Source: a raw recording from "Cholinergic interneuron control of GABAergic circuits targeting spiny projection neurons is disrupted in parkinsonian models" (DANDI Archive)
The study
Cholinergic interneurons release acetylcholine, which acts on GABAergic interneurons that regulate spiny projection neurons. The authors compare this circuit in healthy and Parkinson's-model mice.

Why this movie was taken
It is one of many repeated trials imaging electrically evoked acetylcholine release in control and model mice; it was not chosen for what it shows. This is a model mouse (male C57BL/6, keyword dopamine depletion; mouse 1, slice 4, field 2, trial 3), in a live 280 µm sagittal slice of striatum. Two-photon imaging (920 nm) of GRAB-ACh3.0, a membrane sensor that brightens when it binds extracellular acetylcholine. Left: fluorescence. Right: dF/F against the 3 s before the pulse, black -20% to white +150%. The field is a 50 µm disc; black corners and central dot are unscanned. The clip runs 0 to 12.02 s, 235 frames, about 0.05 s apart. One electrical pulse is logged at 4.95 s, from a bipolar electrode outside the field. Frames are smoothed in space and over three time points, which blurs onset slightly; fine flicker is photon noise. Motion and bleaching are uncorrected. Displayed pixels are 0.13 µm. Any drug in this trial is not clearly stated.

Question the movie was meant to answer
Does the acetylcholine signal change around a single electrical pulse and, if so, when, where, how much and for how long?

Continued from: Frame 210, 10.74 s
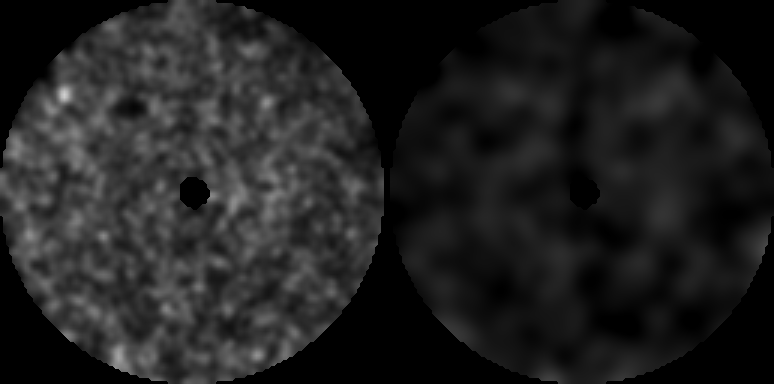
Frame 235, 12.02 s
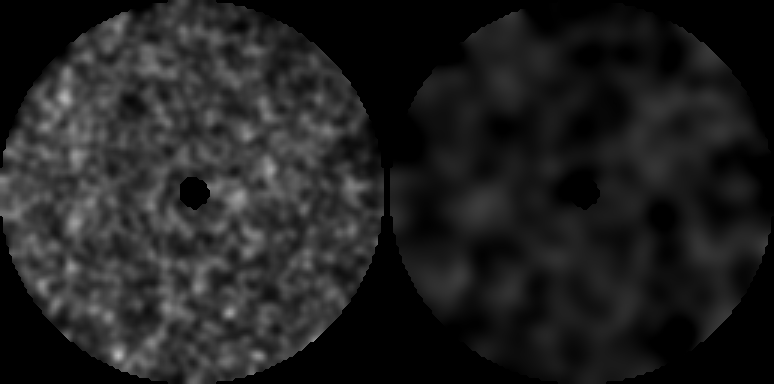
Acetylcholine remains at its resting level to the end of the recording, about 7 s after the pulse, with no late release across the field. Field-wide dF/F sits near -5 to -6%, the end of a slow, smooth decline that bleaching probably explains. A dark pocket beside the centre at 11.15 and 11.40 s is gone by 11.61 s. A small patch between centre and rim, a few micrometres across, brightens to about 25% at 11.76-11.81 s and weakens within about 0.1 s. It is the strongest local transient outside the evoked response, so spontaneous release from a few varicosities is a fair possibility, but one event cannot be told from rare noise or a bright process moving slightly. The stronger mottling in the last frame may reflect less temporal averaging at the clip's end.

The pulse therefore evoked one brief, field-wide release, peaking within about 0.1 s at an average near 77%, down to a few percent by 0.9 s and gone by about 1.3 s. Synchronous axonal release, acetylcholinesterase and sensor unbinding can explain it. Cholinergic terminals in this model mouse evidently can still release together, but how dopamine loss changes that needs control slices and repeated trials.

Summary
Striatal cholinergic interneurons supply dense axons whose acetylcholine acts on nearby neurons until acetylcholinesterase breaks it down. GRAB-ACh3.0 reports that transmitter with a lag. Through 4.83 s the neuropil showed no large, synchronised spontaneous release, while resting fluorescence drifted slowly down, probably from bleaching. At the logged 4.95 s pulse the sensor brightened across the field. The faint interior signal displayed at 4.88 s comes from smoothing with the next frame; the rim followed by 4.98 s, a lag best explained by scan order because control and other model recordings show the same one. The signal peaked at about 4.98-5.03 s, fell by roughly a quarter per 50 ms, was about a third of peak by 5.24 s, still about 4% above the drifting baseline at 5.86 s, and within noise of it by about 6.3 s. One synchronous burst from many axons, followed by enzymatic clearance and sensor unbinding, probably explains this. No second field-wide release or undershoot followed through 12.02 s. The slice itself shifted by about 0.6 µm at the pulse and crept back over 1-2 s, too little to explain the response. Resting tone, and the effect of dopamine loss on it, remain unknown because dF/F subtracts baseline.

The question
Yes: the acetylcholine signal rises around the single pulse, then returns to rest. The movie answers this clearly for presence, approximate timing and duration, and partly for fine location. The rise occurs within about one to two frames of the pulse and spans nearly the whole 50 µm field. It averages 77% dF/F at peak, mostly 65-90%, with patches at 120-140% and less around the centre. The signal decays with a time constant of roughly 0.2 s, leaves a residue of a few percent at 0.9 s, and is gone by about 1.3 s. Its size and speed resemble the one control recording compared (87% peak, about 0.23-0.25 s), but single fields cannot establish or exclude a disease effect. Smoothing limits exact onset and peak, and the trial cannot identify the release mechanism.

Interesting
1. The neuropil around the centre responded less than its surroundings (about 68% against 83%), and stronger and weaker areas largely kept their rank as the signal fell. The pattern survives correction for slice movement, and other recordings do not show the same marked central dip, so a scan artefact is unlikely. Confidence is fairly high that the pattern is real, low that it means uneven release rather than uneven sensor response. Repeat trials, a shifted field and bath-applied acetylcholine would test it.

2. The main decay was quick, with only a small slower tail. Two other fields from the same mouse kept about 10-12% at 0.9 s, against about 4% here and 3% in the control, so late clearance seems to vary between fields. Local differences in acetylcholinesterase, in the amount released or in unstated drugs could cause this. Confidence is moderate that the tail is real, low in its cause. An acetylcholinesterase inhibitor should prolong the signal; in other striatal slices, inhibiting the enzyme lengthened single-pulse GRAB-ACh3.0 decay without significantly changing its peak [PMC13449880].

3. No clear pause or rebound followed the burst. In other slices, pauses after a neighbour's spike last only about 300 ms [PMC7547109], short enough to hide within this decay, and tonic acetylcholine may be too low for its loss to show. Confidence is low. Recording interneuron firing during imaging, and applying a muscarinic antagonist to measure the sensor's resting signal, would help separate these.

